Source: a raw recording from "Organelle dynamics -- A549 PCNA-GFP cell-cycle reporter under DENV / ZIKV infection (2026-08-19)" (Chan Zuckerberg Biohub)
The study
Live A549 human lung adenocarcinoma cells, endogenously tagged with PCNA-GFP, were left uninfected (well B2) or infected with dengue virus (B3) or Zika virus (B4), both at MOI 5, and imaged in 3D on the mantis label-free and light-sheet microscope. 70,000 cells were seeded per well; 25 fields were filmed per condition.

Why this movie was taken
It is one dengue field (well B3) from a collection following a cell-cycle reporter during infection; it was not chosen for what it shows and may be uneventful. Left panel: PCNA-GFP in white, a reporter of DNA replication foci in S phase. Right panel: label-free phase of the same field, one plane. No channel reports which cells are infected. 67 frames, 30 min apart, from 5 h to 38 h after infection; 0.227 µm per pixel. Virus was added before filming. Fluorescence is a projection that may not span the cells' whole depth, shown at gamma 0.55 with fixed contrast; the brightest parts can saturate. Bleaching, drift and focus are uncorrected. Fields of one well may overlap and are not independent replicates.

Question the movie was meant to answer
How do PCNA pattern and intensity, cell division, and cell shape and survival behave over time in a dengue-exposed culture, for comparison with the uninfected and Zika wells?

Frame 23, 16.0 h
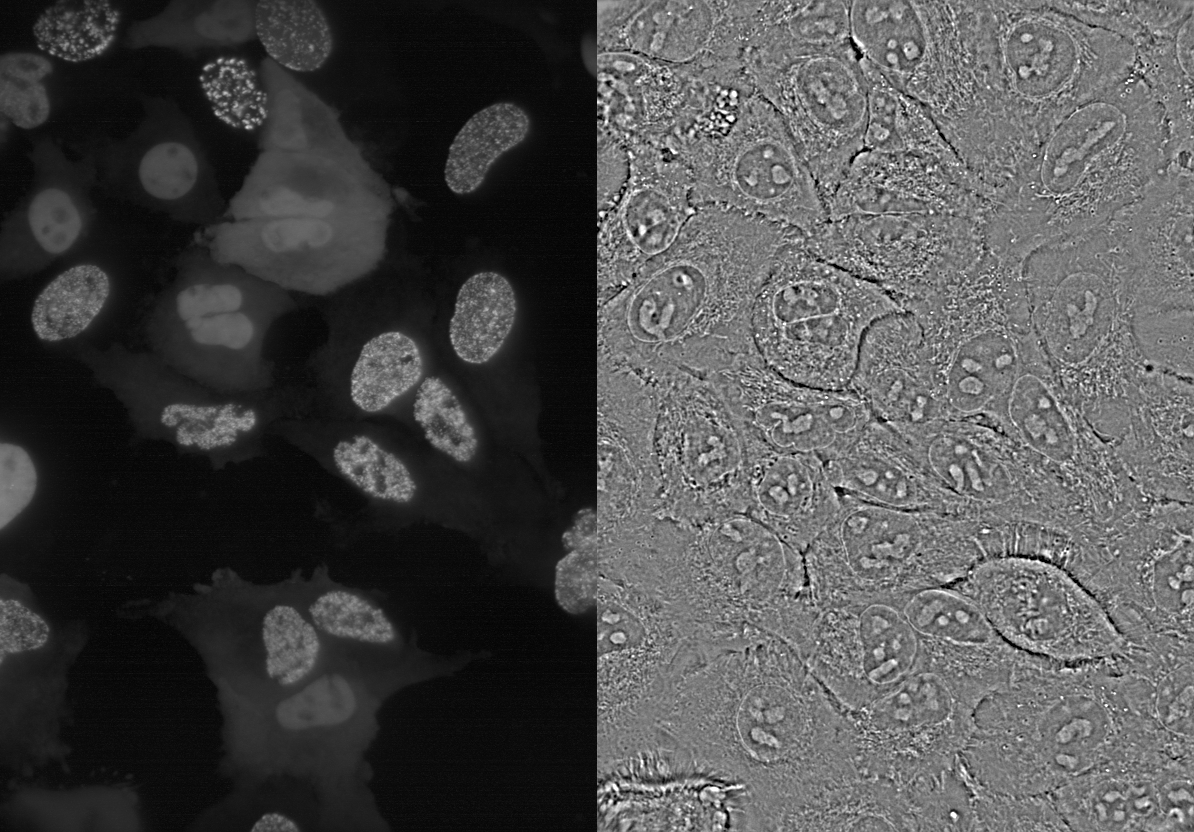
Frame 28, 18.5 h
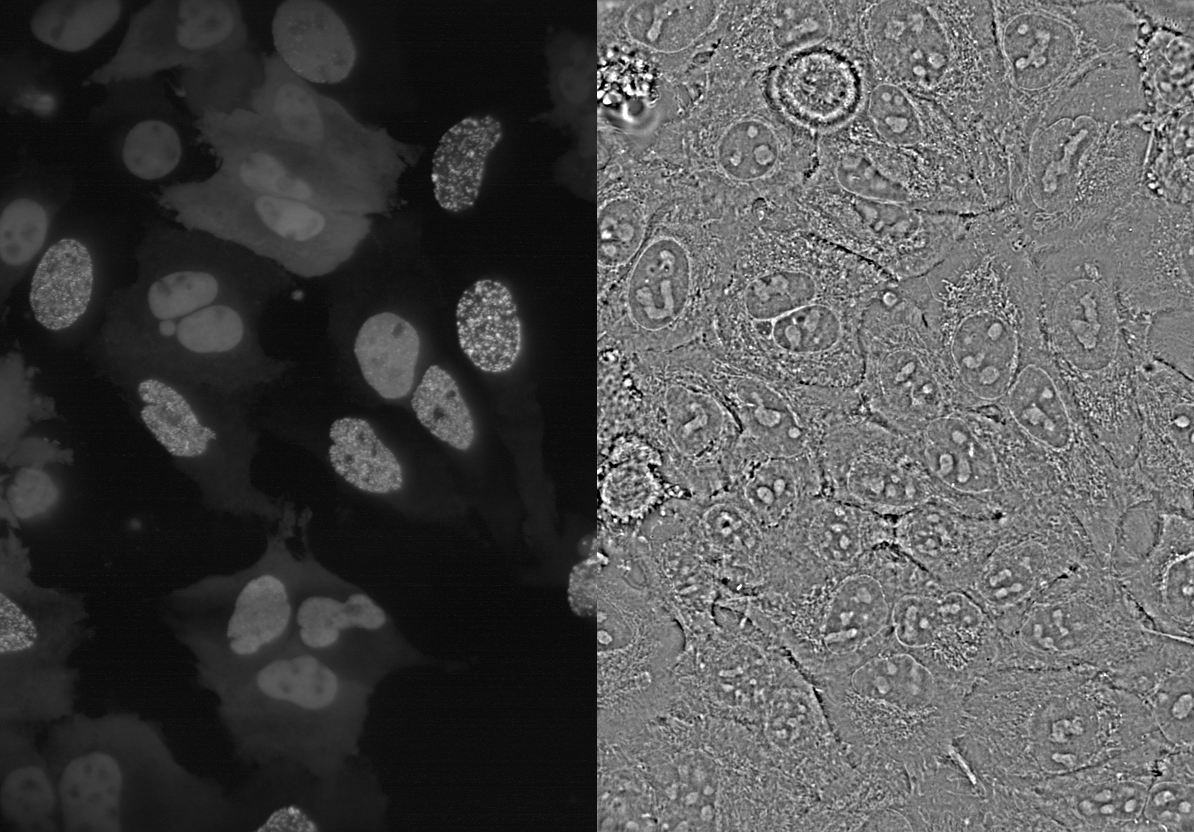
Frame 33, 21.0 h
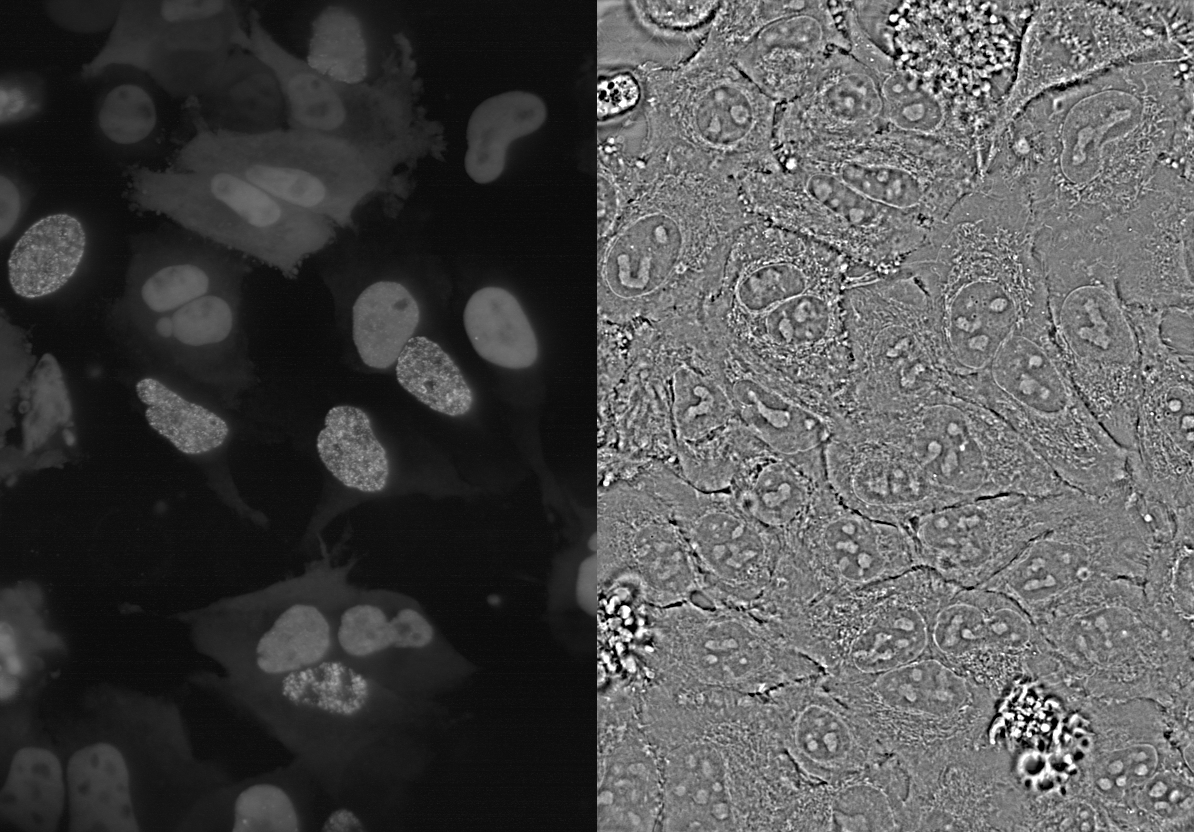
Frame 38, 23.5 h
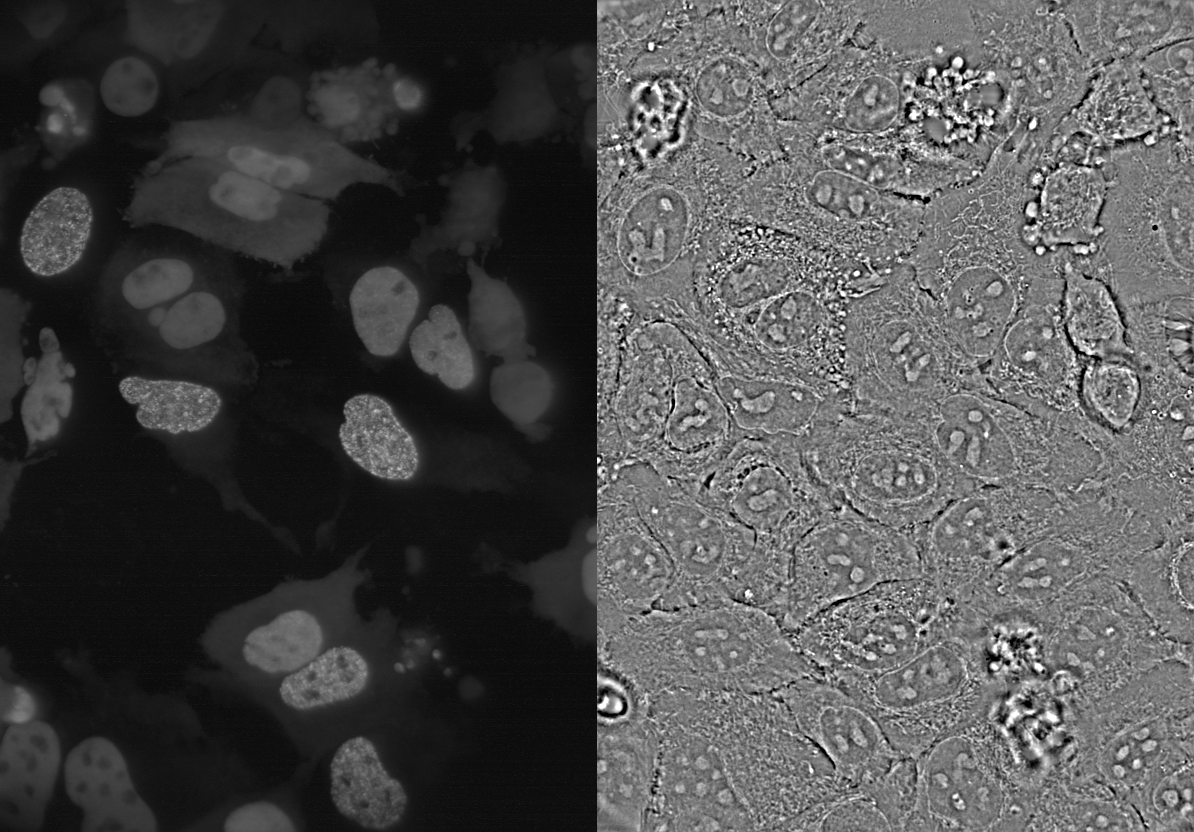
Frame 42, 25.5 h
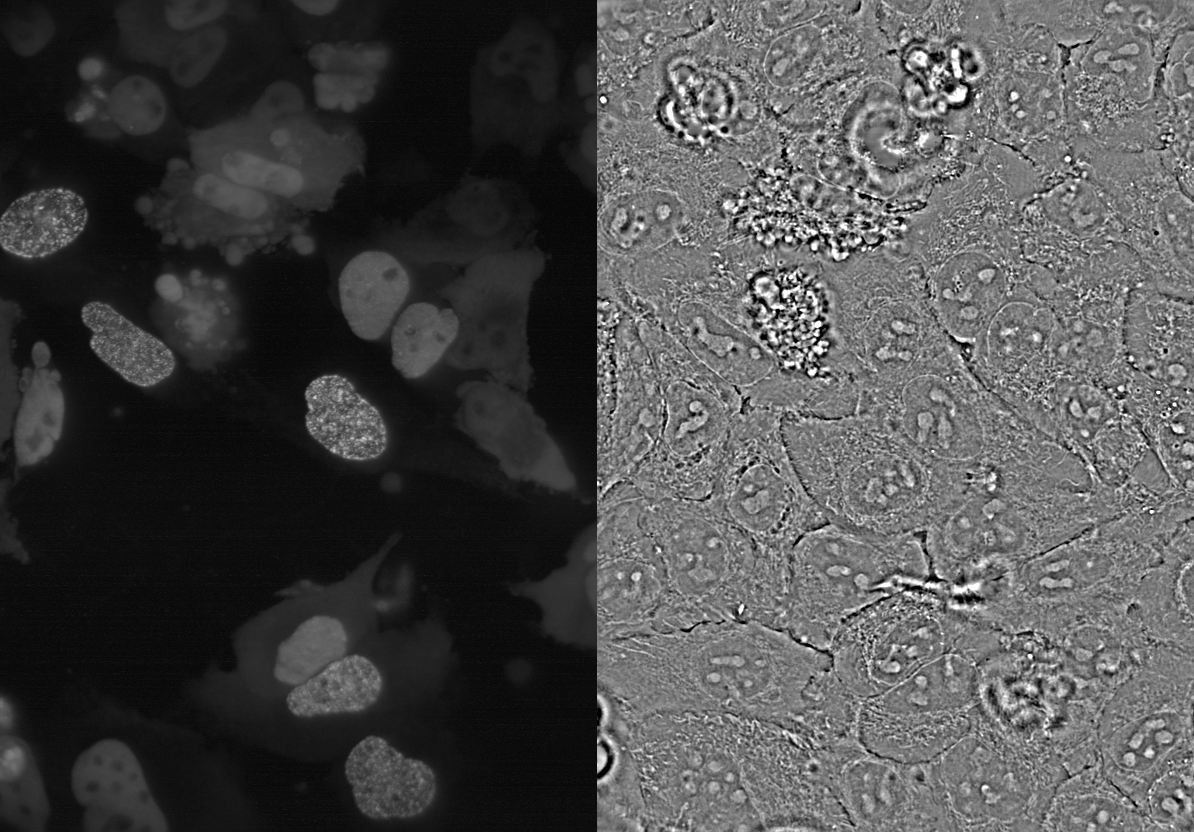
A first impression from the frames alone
Probable sisters enter S together but one loses foci after about 8-9 h and the other after about 22 h. Frames: both nuclei re-form from the same early mitosis, gain bright foci by 14.5 h and look alike until about 20 h. The first thins by 22.5 h, is smooth by 23.5 h and never divides. The other keeps foci, passes through a classic late-S pattern at 35-36 h and clears by 37 h. The notes treat these as separate anomalies. Knowledge: sister cells usually have correlated phase lengths. Inference: the cause probably acted after S entry or was inherited unequally (damage, origin licensing, onset of infection in one sister).

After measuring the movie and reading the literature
In dengue culture, one sister stops copying DNA
In one pair of sister cells in a dengue-exposed culture, DNA-copying spots appeared in both within the same half hour, then vanished early in one (after about 7.5 hours, without the usual final pattern) while the other finished after about 22 hours; such early loss was seen in 9 of 20 later exits from DNA copying in two dengue fields and 0 of 24 in three uninfected fields, one well each.

What cannot be tested here comes first: no channel shows infection, DNA synthesis or stress signalling, each condition is one well, and only six fields were measured. The cause is therefore inferred.

What is seen is clear. One cell in the dengue field divided at 7.0-7.5 h and its daughters can be followed. Both gained replication foci between 14.0 and 14.5 h and looked alike for seven hours. Then foci contrast in the upper sister halved in one frame (0.252 to 0.130 at 22.0 h), without the coarse foci of late S; its nucleus stayed near 3,900 pixels and persisted, undivided, to 38 h. The lower sister kept growing, passed through a normal late-S pattern (contrast 0.67) and cleared at 36.5-37 h, about 22 h after entry. It stayed sharp while its sister went smooth, so focus, bleaching and scaling do not explain the change. A partial-depth projection is unlikely to hide foci for 16 h, but the raw stack was not seen.

The pair belongs to a wider event. All 35 scored S exits in three uninfected fields followed a late-S pattern. At or after 16.5 h, exits without it were 9 of 20 in two dengue fields, 2 of 3 in Zika and 0 of 24 uninfected. The cut-off was set afterwards; over all times the counts are 9 of 26, 2 of 10 and 0 of 35. Verdicts were unblinded and cells are not independent. Two completed uninfected sister pairs differed by about 0.5 and 1-3.5 h.

Several results limit the reading. Eleven of 20 late dengue exits were normal. Another dengue sister pair aborted together, so discordance rests on one pair. Foci came back in some nuclei. Abort times of 17-24 h overlap the normal exits of an uninfected field. GFP falls after normal exits too. The lower sister's 22 h is slightly longer than any uninfected S phase, so it may not be untouched.

My best explanation is that stress linked to the virus-exposed culture stops replication in some cells, and that the sisters differ in infection or its timing. Published timing fits: DENV4 in A549 raises eIF2alpha phosphorylation after 12 h, peaking at 24 h (PMC10653888), and inducing this response slows forks within an hour (PMC7366693). Unequal inherited damage and a well effect remain open. The record has no paper, and limited searches found no report of mid-S loss of PCNA foci in dengue-exposed cells. Next: score all 75 fields blind, then stain tracked sisters for viral antigen, phosphorylated eIF2alpha, p21 and EdU, in normal and PKR-deficient cells.

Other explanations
1. Ordinary sister variation (~7%): 2 completed uninfected pairs differ by ~0.5 and ~1-3.5 h, not 14.5 h, and end with late-S foci. Only 2 pairs, so rare discordance is not excluded.
2. Damage or under-replication inherited unequally, unrelated to virus (~14%): would explain discordance and a smooth, persisting, undivided nucleus. Against: 0 of 35 uninfected exits are of this kind. Not excluded for this pair.
3. Well effect (density, medium, debris) rather than virus (~12%): one well per condition; cannot be tested here.
4. Interferon or bystander signalling instead of direct infection: counted within 'virus-associated'; inseparable here.
5. Early apoptosis (~2% for U): U stays intact for 16 h. It fits some others: the aborted nucleus near (352,628) fragments and dies and Zika track 43 dies.
6. Focus, bleaching, projection or tracking swap (<2%): neighbouring L is sharp in the same frames, identities are clear.
7. L slowed: partly true. L's 22 h exceeds all 17 uncensored uninfected S phases (12-19.5 h by the tracker; up to ~20.5 h by eye), but by little, so the pair's difference has two parts.

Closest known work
Nearest: PMC7366693 (opened at keyword passages): integrated stress response, incl. a PKR activator, slows forks within 1 h and lowers EdU in S-phase cells, mainly U2OS. Same: rapid halt of replication within S. Differs: drugs, no virus, no live PCNA, no sisters.
PMC10653888 (opened at keyword passages): DENV4 and ZIKV trigger PKR-dependent eIF2alpha phosphorylation in A549 after 12 h, peaking at 24 h; translation arrest with DENV4, not ZIKV. Same cell line and time window. Differs: host DNA replication not addressed in the passages read.
PMC9606669 (abstract only): Zika DNA breaks in neural progenitors; no live S-phase readout.
PMC9937006 (abstract only): coronavirus IBV causes S-phase arrest via pol delta p50; different virus, not live PCNA.
PMC5464964 (abstract only): endogenous PCNA reporter for single-cell cell-cycle analysis; no infection.
PMC5364389 (abstract only): S-phase damage in the mother raises p21 in daughters; arrest is in G1, not mid-S.
Left as new: live single-cell loss of PCNA foci in mid-S in a dengue-exposed culture, once with discordant sisters. Not found in seven searches of titles and abstracts, which is a limited search; virus-induced S-phase disturbance in general is known.

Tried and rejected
First segmentation over-split nuclei and was dropped. Mask propagation is unreliable before ~15.5 h; early lineage was read by eye. A second segmentation crashed and was repaired. Low-contrast exits included false positives: main tracks 8, 14, 50 and B_3_0132 tracks 81, 156 show a late-S pattern; B_3_0132 tracks 28, 68 are image-edge artefacts; track 69 fades gradually and was excluded. Main track 17, counted as abort, lies near the top edge, and the S entry of B_3_0132 track 61 is censored, so S ages of 2-10 h are approximate. The detector missed some exits: L (normal) and main track 32 (abort) in dengue, B_2_0026 tracks 2 and 29 (normal, contrast 0.53 and 0.50) in uninfected; adding them by hand gives 10 of 22 vs 0 of 26. Automatic U area ratio (1.03) and N integrated intensity (789 -> 1,357) disagree with the mask tracker (U about 3,100 -> 3,900; N falling); N's late crop contains a second nucleus, so a segmentation merge is likely. Not every loss is abrupt: N takes about 1 h (0.254, 0.192, 0.115) and track 32 fades over about 3 h. Rejected: 'discordant sisters are the dengue phenotype' (the other traced dengue pair both abort); GFP decline as evidence (seen in normal uninfected exits). Overlap between the two dengue fields was not formally tested.

